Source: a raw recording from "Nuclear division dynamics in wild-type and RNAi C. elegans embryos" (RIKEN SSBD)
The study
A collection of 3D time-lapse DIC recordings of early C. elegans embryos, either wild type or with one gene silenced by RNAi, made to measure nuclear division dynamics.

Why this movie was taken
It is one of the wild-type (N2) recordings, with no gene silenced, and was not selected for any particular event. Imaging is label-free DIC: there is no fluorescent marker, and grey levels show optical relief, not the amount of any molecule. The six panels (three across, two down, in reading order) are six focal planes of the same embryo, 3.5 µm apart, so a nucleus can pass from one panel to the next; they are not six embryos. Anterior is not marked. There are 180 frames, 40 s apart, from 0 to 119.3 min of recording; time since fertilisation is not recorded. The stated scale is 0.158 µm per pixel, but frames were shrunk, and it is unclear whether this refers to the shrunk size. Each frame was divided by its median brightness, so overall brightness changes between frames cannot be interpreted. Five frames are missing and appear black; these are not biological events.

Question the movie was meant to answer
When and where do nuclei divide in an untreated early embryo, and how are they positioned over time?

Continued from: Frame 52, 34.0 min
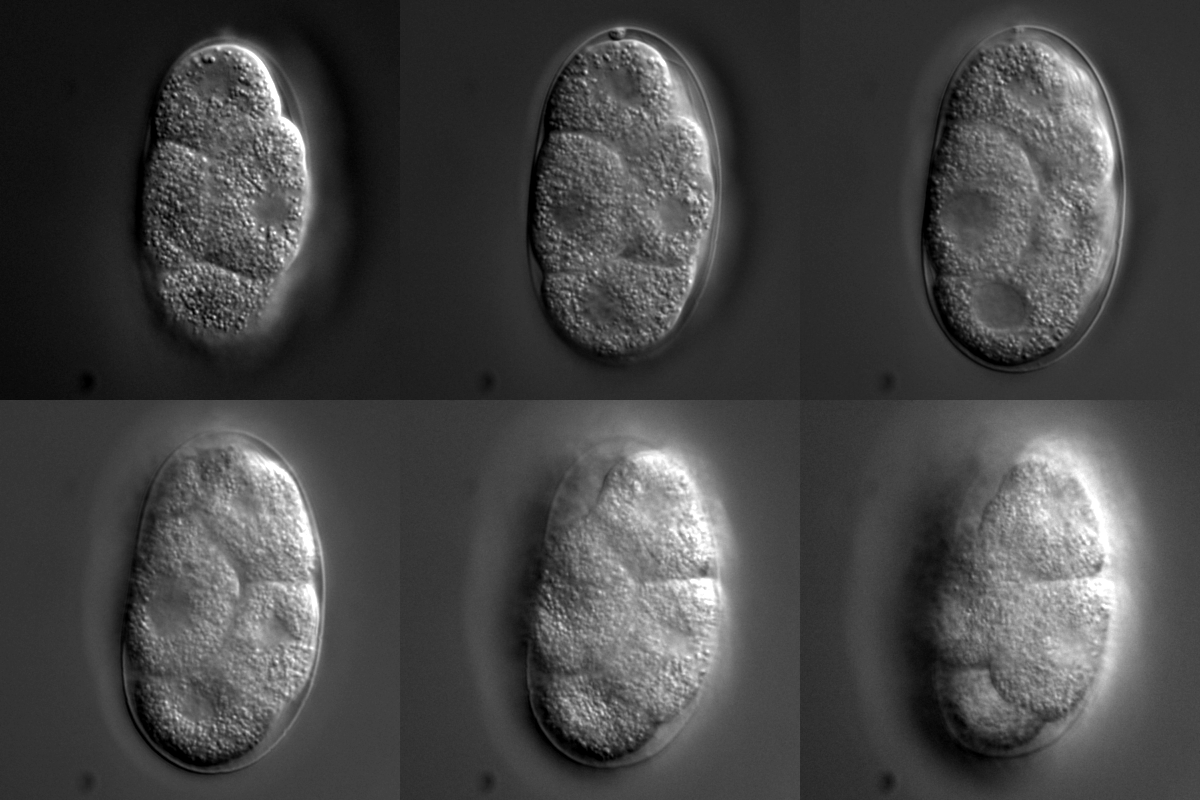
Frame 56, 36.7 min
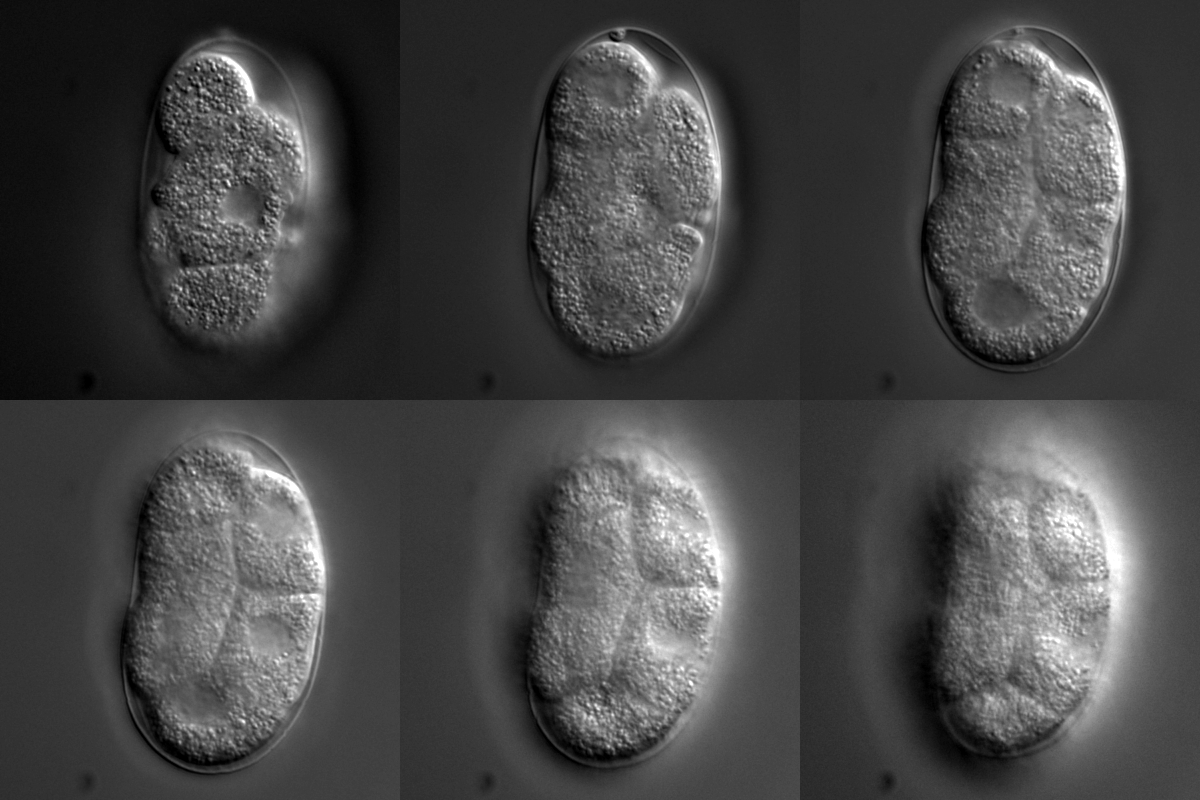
ABa and ABp have given rise to four AB daughters, and EMS has entered mitosis ahead of P2. Together with undivided EMS and P2, this makes a six-cell arrangement. Reformed nuclei lie in separate cells at different depths: anterior ABal and ABpl in the shallower planes, ABar and ABpr in the deeper ones. DIC cannot show final abscission. The shallow cells sit farther anterior than their deep sisters, supporting the chiral skew and the shallow side as left.

EMS's nuclear edge faded by 34.7 min and was lost by about 35.3 min, indicating envelope breakdown. EMS then stretched along the ventral side at 36.0–36.7 min, pressing past the AB daughters toward the anterior. Faint lengthwise striations at 36.0 min may be spindle fibres, and the rapid elongation suggests anaphase, but no furrow is definite. In other work, Wnt and Src signals from P2 align this spindle anterior–posterior, so that it yields MS and E. P2 keeps a round nucleus, so its cycle still lags.

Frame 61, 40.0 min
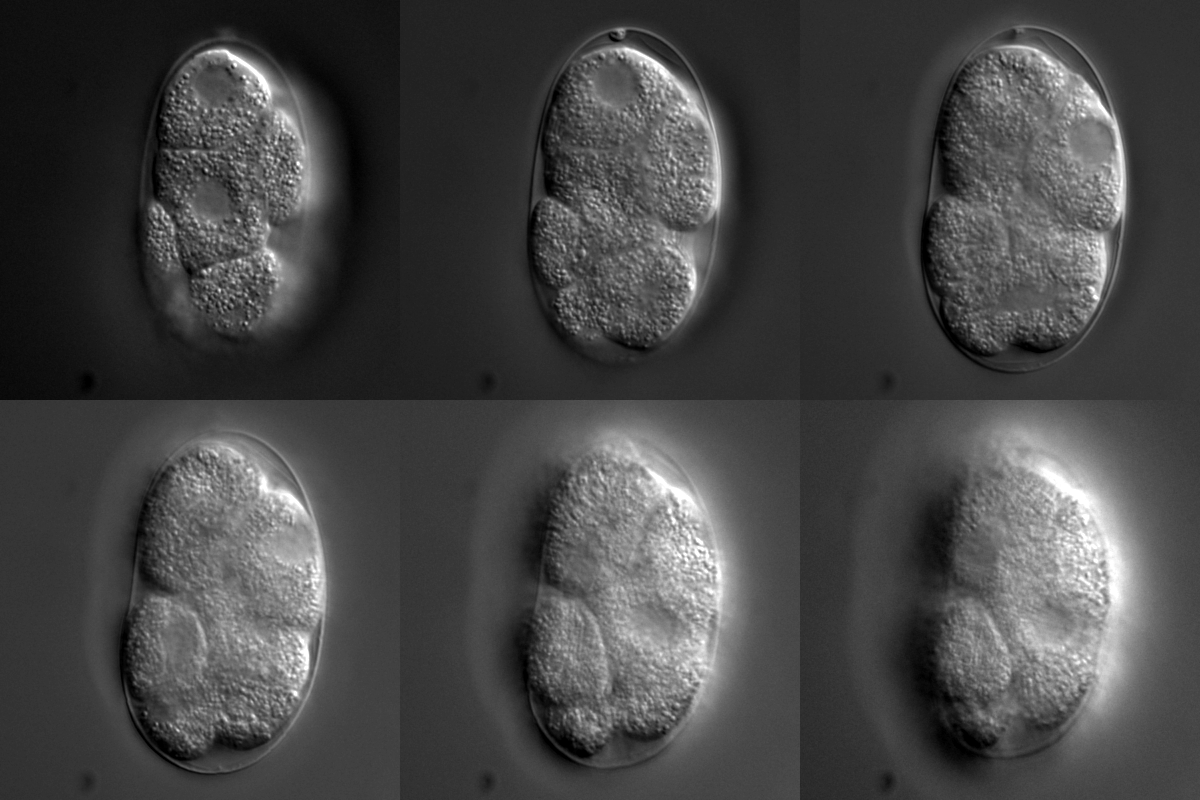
EMS has divided into anterior MS and posterior E, and P2 is now dividing behind it, so the embryo is passing from seven cells toward eight. EMS's furrow had cut in from the ventral side by 37.3 min, and a boundary separated its daughters at 38.0 min. E then rounded into a sharply edged oval, as expected while its cortex is still tense after mitosis. Smooth areas in E and MS are probably reforming nuclei.

P2's nucleus flattened and blurred by 38.7 min. By 40.0 min a smooth transverse band replaced it and the posterior surface was notched, consistent with anaphase and early cytokinesis; closure is not clear. The small ventral lobe touching E is probably future P3, and the larger dorsal part C. In other work, P2 reverses its polarity, keeping the germline daughter beside E.

The AB daughters remain in interphase with round nuclei. ABpl and its nucleus have moved ventrally across the left side, probably through continuing chiral rearrangement.

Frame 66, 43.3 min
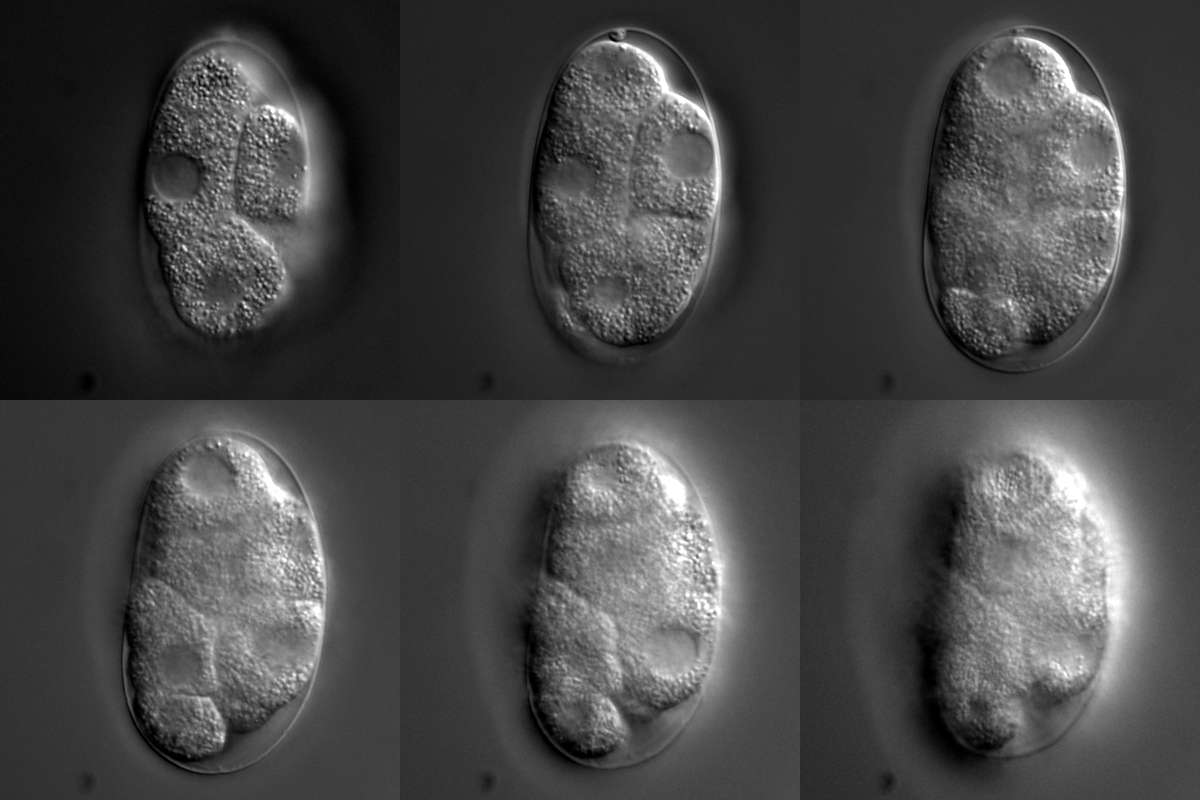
P2 has finished its unequal division, bringing the embryo to eight cells, and the whole cell mass appears to have rolled within the eggshell. By 40.7 min a deep cleft set small P3 apart from larger C. C's nucleus reformed from about 42.0 min, and P3 now lies sharply bounded beside E, supporting the earlier identities.

The cells shifted together, mostly by 42.0 min. ABpl's nucleus moved to the ventral edge, E and P3 withdrew from the shallow planes, and ABar and C rose into them, while ABpr's nucleus moved dorsally and shallower. Such linked motion fits a roll about the long axis better than separate migrations, so some of ABpl's earlier ventral shift may also be rolling. ABal's nucleus sank several planes, perhaps with added local rearrangement.

ABar now meets C along a sharp border; in other work, Wnt signalling from C orients ABar's spindle. The AB nuclei remain round, with no clear envelope breakdown.

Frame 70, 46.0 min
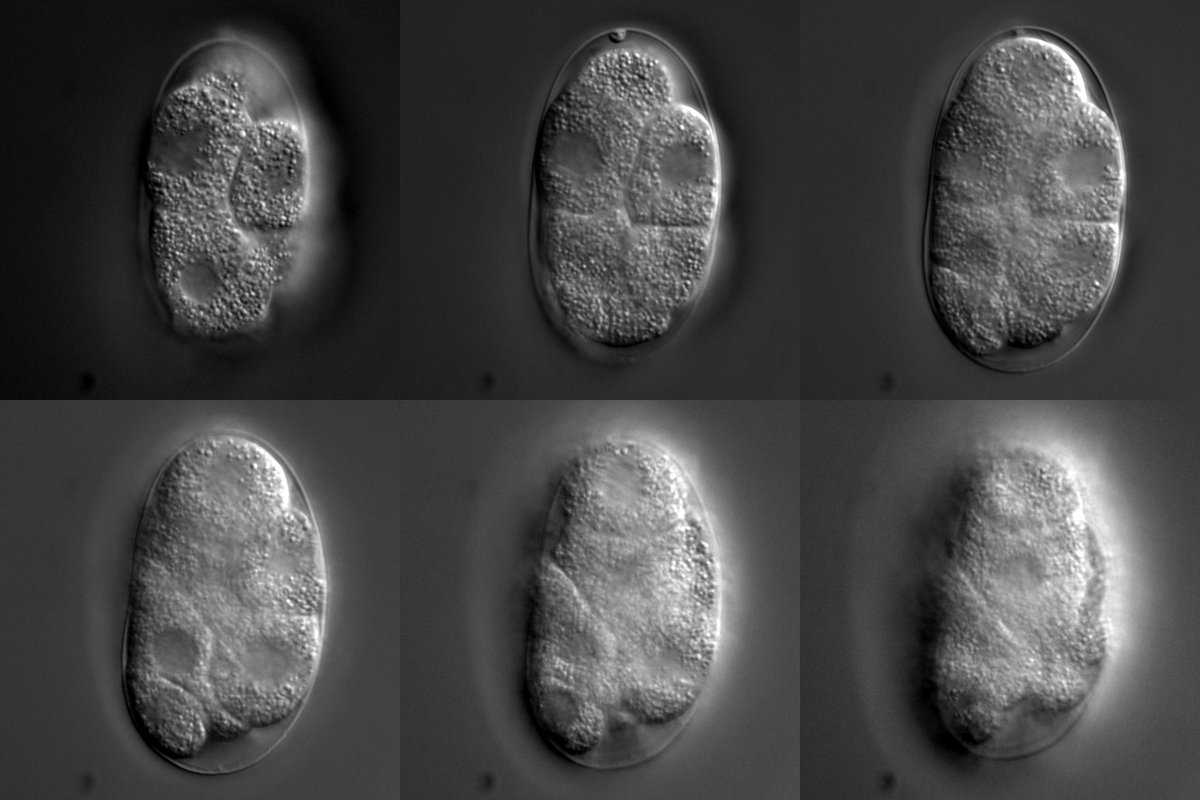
The four AB daughters are now entering mitosis nearly together, while C, MS, E and P3 stay in interphase, so the AB lineage still leads. At 44.0–44.7 min the AB nuclei were still round. By 46.0 min ABpl's and ABar's nuclei had become uneven at the rim and deep ABal's had blurred, while ABpr's was still a round disc, so ABpr may trail its cousins by less than a minute. This suggests nuclear envelope breakdown is starting, driven by rising CDK1 activity. No AB cell shows a furrow or clearly elongated spindle, so division axes cannot yet be read.

ABpl has drawn back from the anterior shell in the shallowest plane and ABar has become rounder, as expected when mitotic cortex stiffens. The border with C, previously sharp mainly at ABar, now also runs across to ABpl's side.

C and E keep distinct round nuclei, MS's has become clearer in the deepest plane, and P3 now shows a small nucleus on its E-facing side, probably rebuilt after division.

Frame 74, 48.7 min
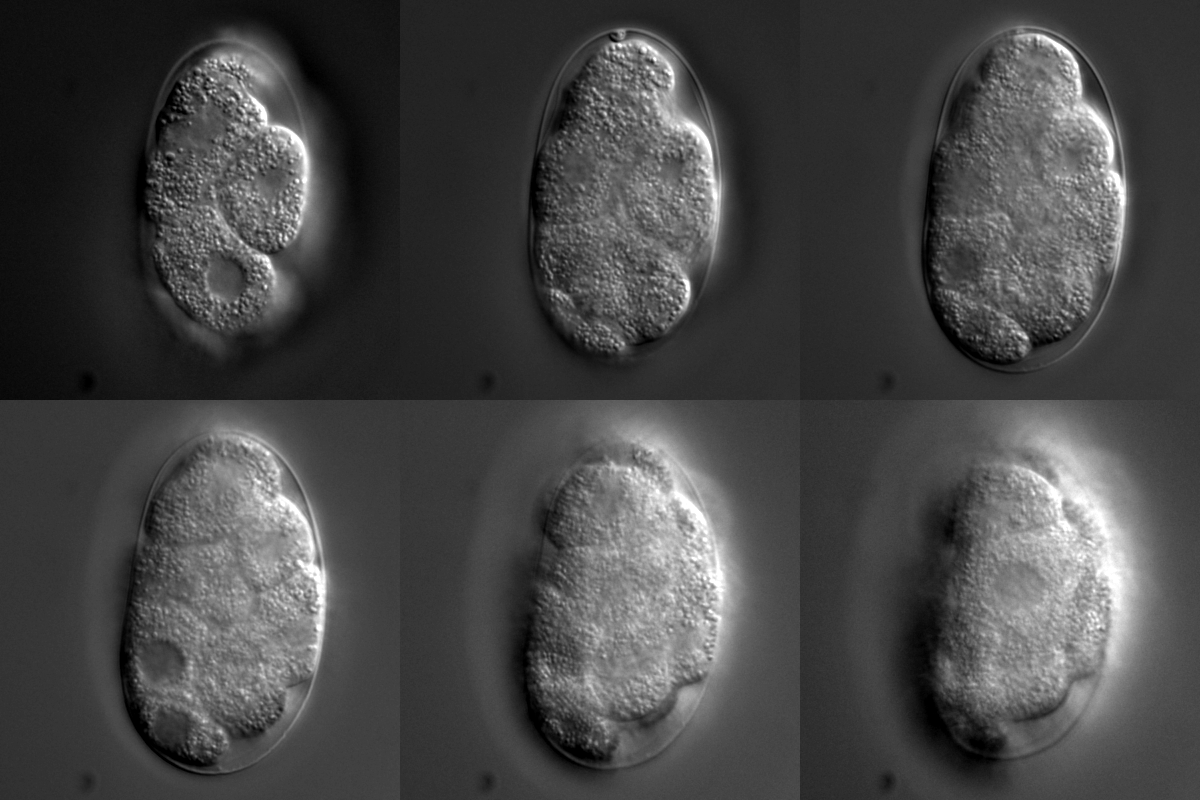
The four AB daughters have moved through mitosis into elongation and early cytokinesis, heading toward eight AB cells, while MS, E, C and P3 still hold round nuclei. At 46.7–47.3 min ABpl's and ABar's nuclear areas were diffuse. At 48.0 min the cells changed shape abruptly: ABar lengthened obliquely over C, replacing their straight transverse border, while ABpl's mass extended anteriorly. New notches on ABar's flank and a fresh boundary near the anterior end in the deeper planes suggest furrows, but complete separation is not clear.

Anaphase spindles probably drive this lengthening, and cells in the tight shell must yield. C's nucleus has shifted toward the dorsal side. E and P3 have risen about one plane, while E's oblique deep border with its sister MS, whose nucleus lies just across it, is no longer seen. ABpr stretching in the deep planes could displace them, though a slight roll is possible. ABar's reach toward C is compatible with the known Wnt-oriented spindle, but its poles are not resolved here.

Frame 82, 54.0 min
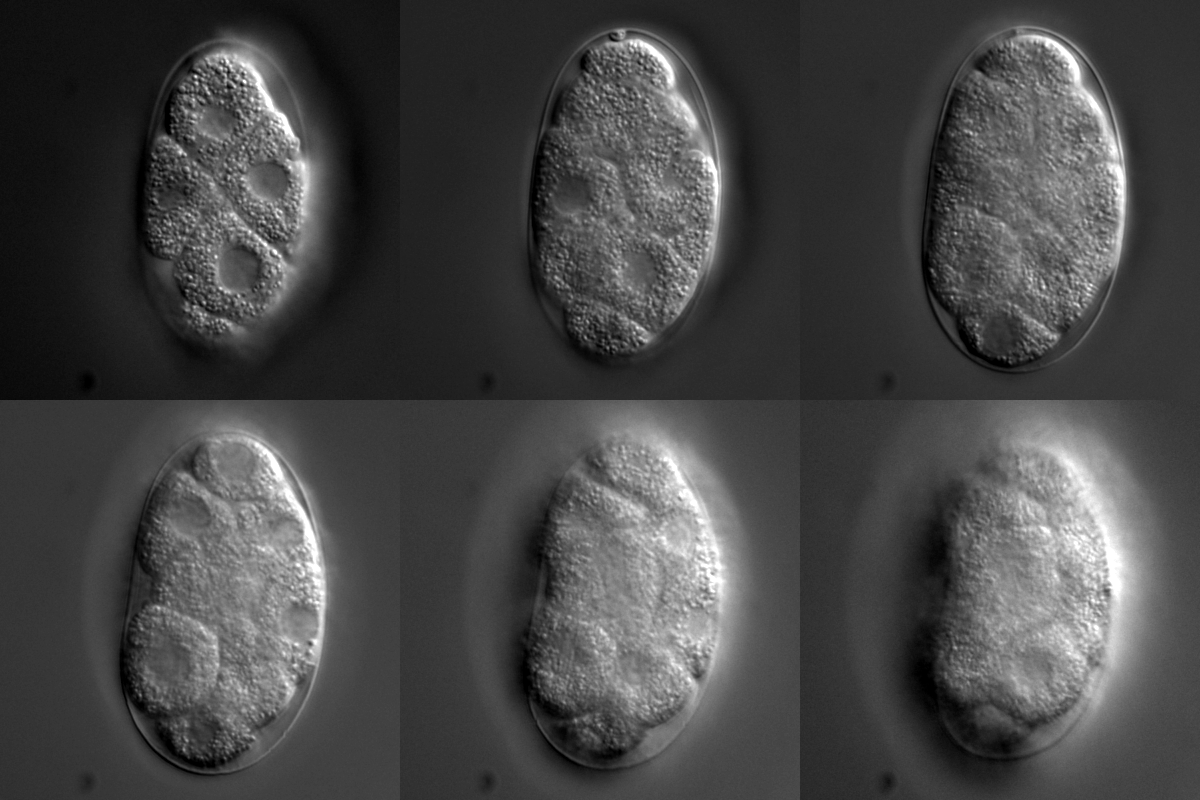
The embryo has completed the AB round and reached a 12-cell arrangement: eight AB cells plus MS, E, C and P3. MS has now entered mitosis, with E close behind. AB furrows deepened between 48.7 and 50.7 min and nuclei reformed by about 52 min. Eight probable AB nuclei can now be found: three in the shallow planes, four at mid-depth and one deep near the posterior. The AB cells have flattened against one another and the outline is smoother, as expected when cortical tension falls and adhesion spreads.

MS's nucleus, in the deepest plane, enlarged and lengthened until 52.0 min, blurred at 53.3 min and is now gone, indicating envelope breakdown. E has rounded into a sharply edged sphere with an enlarged, indistinct nucleus, so it is probably in prophase or prometaphase. C and P3 retain nuclei, consistent with their slower cycles. C has moved anteriorly and dorsally, while P3 has risen and centred at the posterior pole, probably displaced by neighbouring divisions or another slight roll.

In other work, MS signals through Notch to anterior AB cells at this stage; DIC cannot show that.

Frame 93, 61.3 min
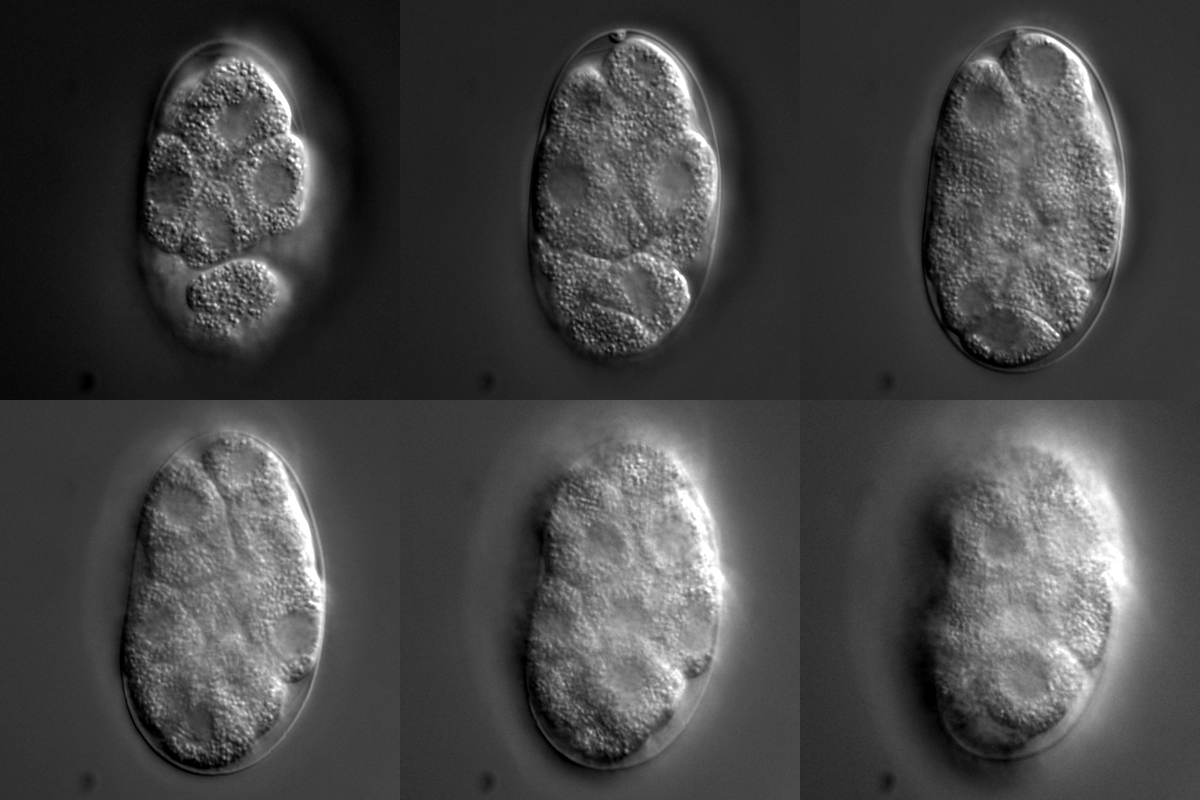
The MS and E divisions are followed by that of C, taking the embryo from 12 cells to a probable 15-cell arrangement: eight AB cells, two daughters each of MS, E and C, and P3. E lengthened along the embryo by 55.3 min, and by 56.7 min its large sphere had been replaced by smaller cells, as expected for Ea and Ep. MS probably divided at about the same time, but its deep position hides the furrow.

C's nucleus enlarged until 56.7 min, lost definition and gave way to an elongated smooth zone by 58.7 min, consistent with a spindle. C stretched and pinched at 60.0 min, and a transverse cleft now separates probable Ca and Cp.

P3 retains a nucleus at the posterior pole, fitting the germline's slower cycle. The AB nuclei remain round, so their next mitosis has not clearly begun. Two anterior AB cells have risen about one plane and become separated by a cleft, perhaps pushed by MS division below, although a roll could contribute.

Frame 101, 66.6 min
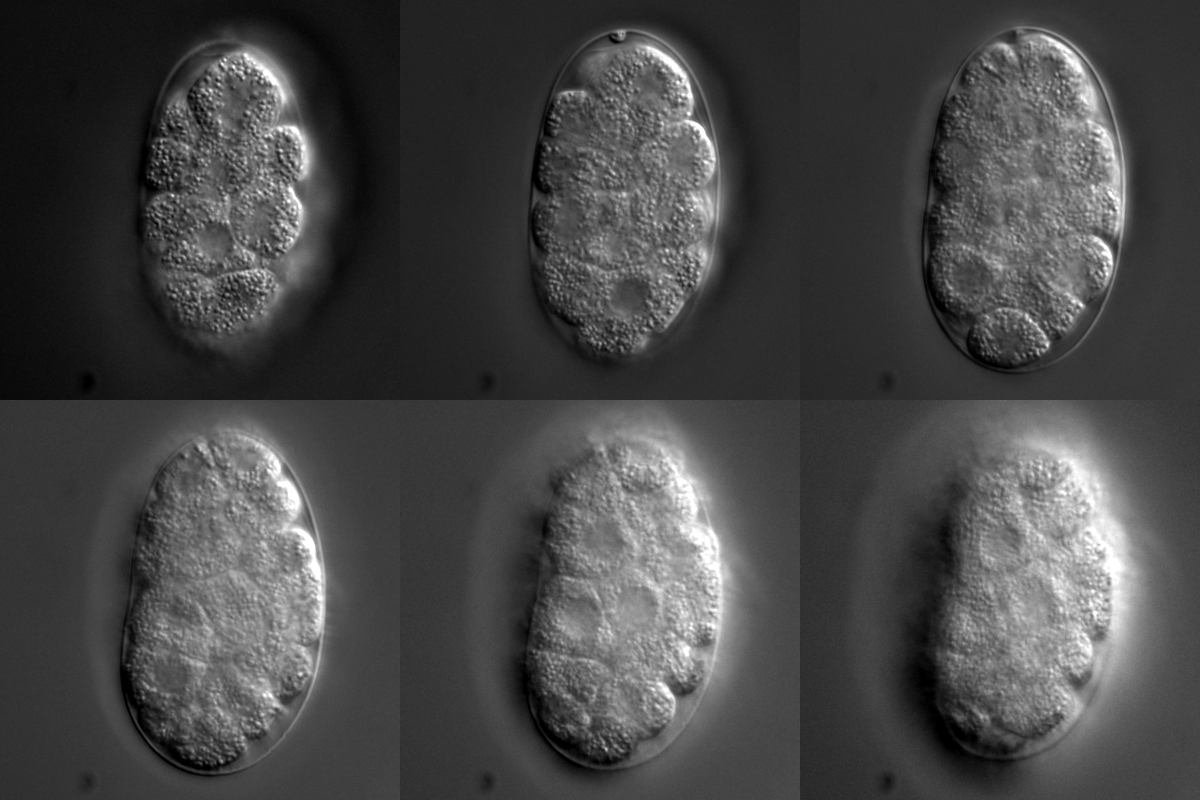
The AB lineage has gone through its next near-synchronous mitosis, taking eight AB cells toward 16 and the embryo from about 15 cells toward 23, though not every new boundary can be traced. The large AB nuclei began to blur near 64 min, and most had lost their contrast by 65.3 min, as expected at envelope breakdown; the deep posterior one went slightly earlier and one at the anterior end slightly later. By 66.0 min the flanking cells had stretched along the embryo's length, and by 66.6 min notches split them, scalloping the outline as contractile rings closed. The deep posterior cell also gained a new border, supporting its AB identity. The cleft between the anterior AB cells filled in as neighbours reshaped.

Round nuclei persist posteriorly and deep, probably in the younger C, E and MS daughters, whose cycles are offset from AB's.

P3, already a sharply bounded cell at the posterior pole, lost its nuclear rim between about 64 and 65.3 min. This suggests it has entered mitosis, later than its sister C; separate P4 and D cells are not yet evident.

